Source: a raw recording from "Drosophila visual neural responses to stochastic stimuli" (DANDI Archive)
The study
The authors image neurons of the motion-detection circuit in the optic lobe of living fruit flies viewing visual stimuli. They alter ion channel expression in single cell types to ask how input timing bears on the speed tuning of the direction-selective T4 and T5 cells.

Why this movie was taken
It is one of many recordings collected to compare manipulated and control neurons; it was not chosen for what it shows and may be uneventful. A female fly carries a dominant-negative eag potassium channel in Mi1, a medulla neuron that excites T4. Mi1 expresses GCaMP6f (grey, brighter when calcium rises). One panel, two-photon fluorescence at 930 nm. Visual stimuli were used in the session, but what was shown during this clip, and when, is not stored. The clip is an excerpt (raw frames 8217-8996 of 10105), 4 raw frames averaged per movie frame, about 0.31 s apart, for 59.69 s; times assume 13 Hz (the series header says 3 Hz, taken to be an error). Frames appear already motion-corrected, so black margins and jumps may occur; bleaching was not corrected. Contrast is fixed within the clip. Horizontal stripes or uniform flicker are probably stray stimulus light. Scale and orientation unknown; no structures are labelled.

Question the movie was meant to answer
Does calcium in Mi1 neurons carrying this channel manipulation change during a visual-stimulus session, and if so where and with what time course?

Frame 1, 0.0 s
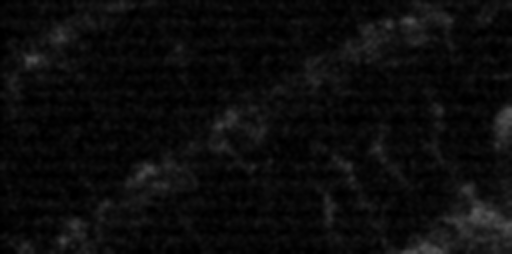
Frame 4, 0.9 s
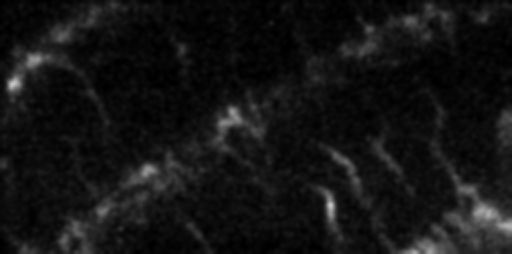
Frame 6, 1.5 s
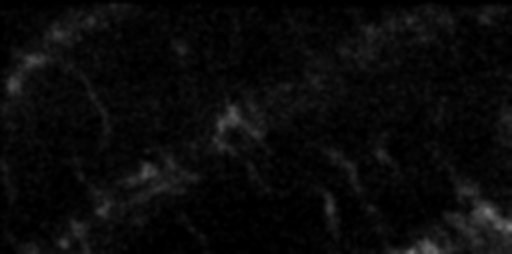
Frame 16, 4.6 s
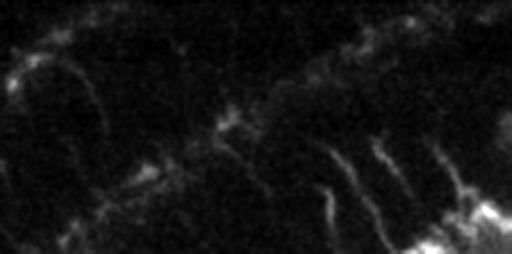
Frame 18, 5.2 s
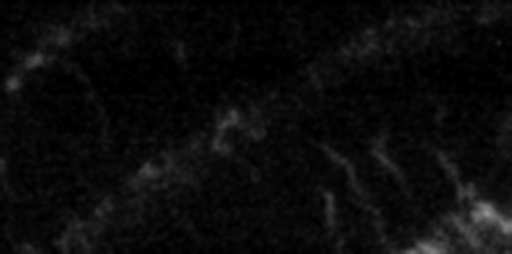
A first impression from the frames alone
Horizontal striping may be a usable stimulus clock, possibly appearing before the calcium rise. Faint horizontal stripes are visible in many frames of the raised half (5.8, 18.5, 27.1, 38.5-39.1, 47.7 and 56.0-59.7 s) and weak or absent in many frames of the other half (0.9, 4.6, 13.2, 22.8, 32.6 and 52.6 s). At 35.7 s striping seems present one frame before the neurites rise at 36.0 s. If this is screen light, it recovers the missing stimulus timing, suggests that the neurites near the mass prefer the brighter half, and limits onset latency to about one movie frame. An ON preference would match known Mi1 physiology. The stray-light origin is likely but not proven, and stripes at 0.0 s coincide with dim neurites.

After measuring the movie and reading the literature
Stray screen light reveals the hidden stimulus schedule
In six of six fly-brain movies, faint background stripes, almost certainly leaked light from the stimulus screen, switch on and off every five seconds; they mark when the stimulus changed between a steadier and a more strongly flickering state, with no sign in this movie that it became brighter.

Mi1 neurons carry light-increment signals to the motion detector T4, and reading their calcium requires knowing what the fly saw. The archive lacks that. The first reader proposed that faint background stripes could replace it, and that they mark a brighter half-cycle preferred by neurites near the bright mass.

No stimulus log, raw frames or outside-tissue margin was available, so the source of the light is inferred. The clock itself holds. Stripes have one sharp spatial frequency and switch as a near square wave every 5 s in six of six movies; all 36 striped epochs scored exceed the unstriped epochs of their movie. Four distinct start times in the 10105-frame recordings fall on one schedule (chance 0.003); the longer, sixth recording is out of phase.

The brighter-half reading fails here. Darkest-pixel means are 81.7 and 81.6, but variability is about three times larger without stripes, as in every movie. In other movies the mean differs by -7 to +5%, without a common sign, so equal luminance cannot be claimed for all.

One pair of movies, from different flies at the same raw frames, tests the origin. Unstriped backgrounds fluctuate together (r 0.61; 0.43 after removing each fly's neurons; 0 of 265 shuffles each). This favours leaked stochastic flicker. With stripes the agreement is weak, and vanishes when neurons are removed (r 0.10, 14 of 44 shuffles as high), although main neurons still follow the control fly's background (r 0.53). Whether the striped state is weak flicker or steady grey is therefore open. A projector near 180 Hz fits the row spacing, but its phase was incoherent between frames.

The neurites near the mass are 2.0-2.6 times higher with stripes in all six epochs, and the upper left is lower. This is a response to stimulus state, not shown to be brightness preference, and it nearly reverses in another recording of the same fly. The one-frame lead at 35.7 s exists, but neurites were later in 3 of 6 onsets and earlier in 3.

Could processing produce this? Averaging four frames and motion correction can change stripe strength and phase. They cannot easily create 5-s switching locked across flies, together with variance and neuronal changes. Averaging hides fast flicker, so variances are underestimates. Dark clipping is commoner without stripes (5.6% vs 2.2% in main) and slightly inflates that mean. The excerpt covers only six cycles.

Stimulus bleed-through in Mi1 imaging was already reported (PMC6823504); the source paper could not be opened. What remains new is a practical clock for this archive, not a biological finding.

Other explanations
1) Striped half brighter, neurites prefer brightness (first reader): about 0.05. Darkest-pixel difference striped vs unstriped is +0.2% main, +1.0%, +5.3% (control), -7.2%, -1.6%, -4.0% (GluClRNAi): no common sign. The three larger differences share the sign of the neuron signal, so may be tissue haze; equal luminance is shown well only in main and its same-fly recording. Main-movie neurons do follow background light positively within halves (r 0.55, 0.47), compatible with an ON cell, but residual bleed could contribute.
2) Steady grey in the striped half, about 0.35. For: shared striped background is only r 0.23 in darkest pixels (0 of 44 shuffles, one epoch -0.37) and 0.10 after removing neurons (14 of 44 shuffles as high); neurons of the two flies do not agree there (r 0.08). Against: main neurons do follow the control fly's background in that half (r 0.53, 0 of 44, 4 of 5 epochs).
3) Constant-mean spatial pattern in the striped half: about 0.1, untested.
4) Electronic or scanner interference: below 0.02; it would not share frame-specific fluctuation between flies.
5) Tissue motion or display scaling: below 0.02 for the stripes (fixed contrast).

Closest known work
Nearest opened: PMC6823504 (Methods read): two-photon Mi1 imaging during binary full-field stochastic flicker (+-0.9; +-0.2 or +-0.9 for glutamate), 0.6 ms per line, about 13 frames/s, 'mild bleed-through from the visual stimulus was subtracted'. Same: cell type, scan rate, screen light in the image. Differs: voltage and glutamate sensors; in the passages read no stripes, 5-s alternation, or use of bleed-through as a clock. Left as new: only that bleed-through in this archive restores the epoch schedule. PMC13211874 (passages opened): Mi1 GCaMP6f responds to full-field ON; no stray-light clock in passages read. PMC7515906 and PMC10082110: search openings only, on filters for simultaneous projection and on DLP photometry.

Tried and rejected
Stripe phase advance per frame, to fix the projector rate: incoherent, R 0.08-0.15. Consistent stripe-before-neurite latency: none, 3 of 6. Striped-half shared light as proof of weak flicker: first test r 0.41, 0 of 44 shuffles, but a circular-shift null was inconclusive (0.26 vs null max 0.28) and removing neurons left r 0.10. The shared-sd ratio resembling 0.2/0.9 (0.22 a check, 0.28 a check, 0.15-0.20) is unstable and depends on that same failed signal; withdrawn as evidence. Main background against control neurons: r 0.05 striped, 0.09 unstriped, no agreement. Left-right background agreement also occurs in striped halves (r 0.56-0.78), so alone it does not prove stray light. Left-right row-profile agreement does not differ between halves (0.45 vs 0.48 main). Repeated noise sequences: pairs up to r 0.98 are the best of about 500 comparisons, not claimed.

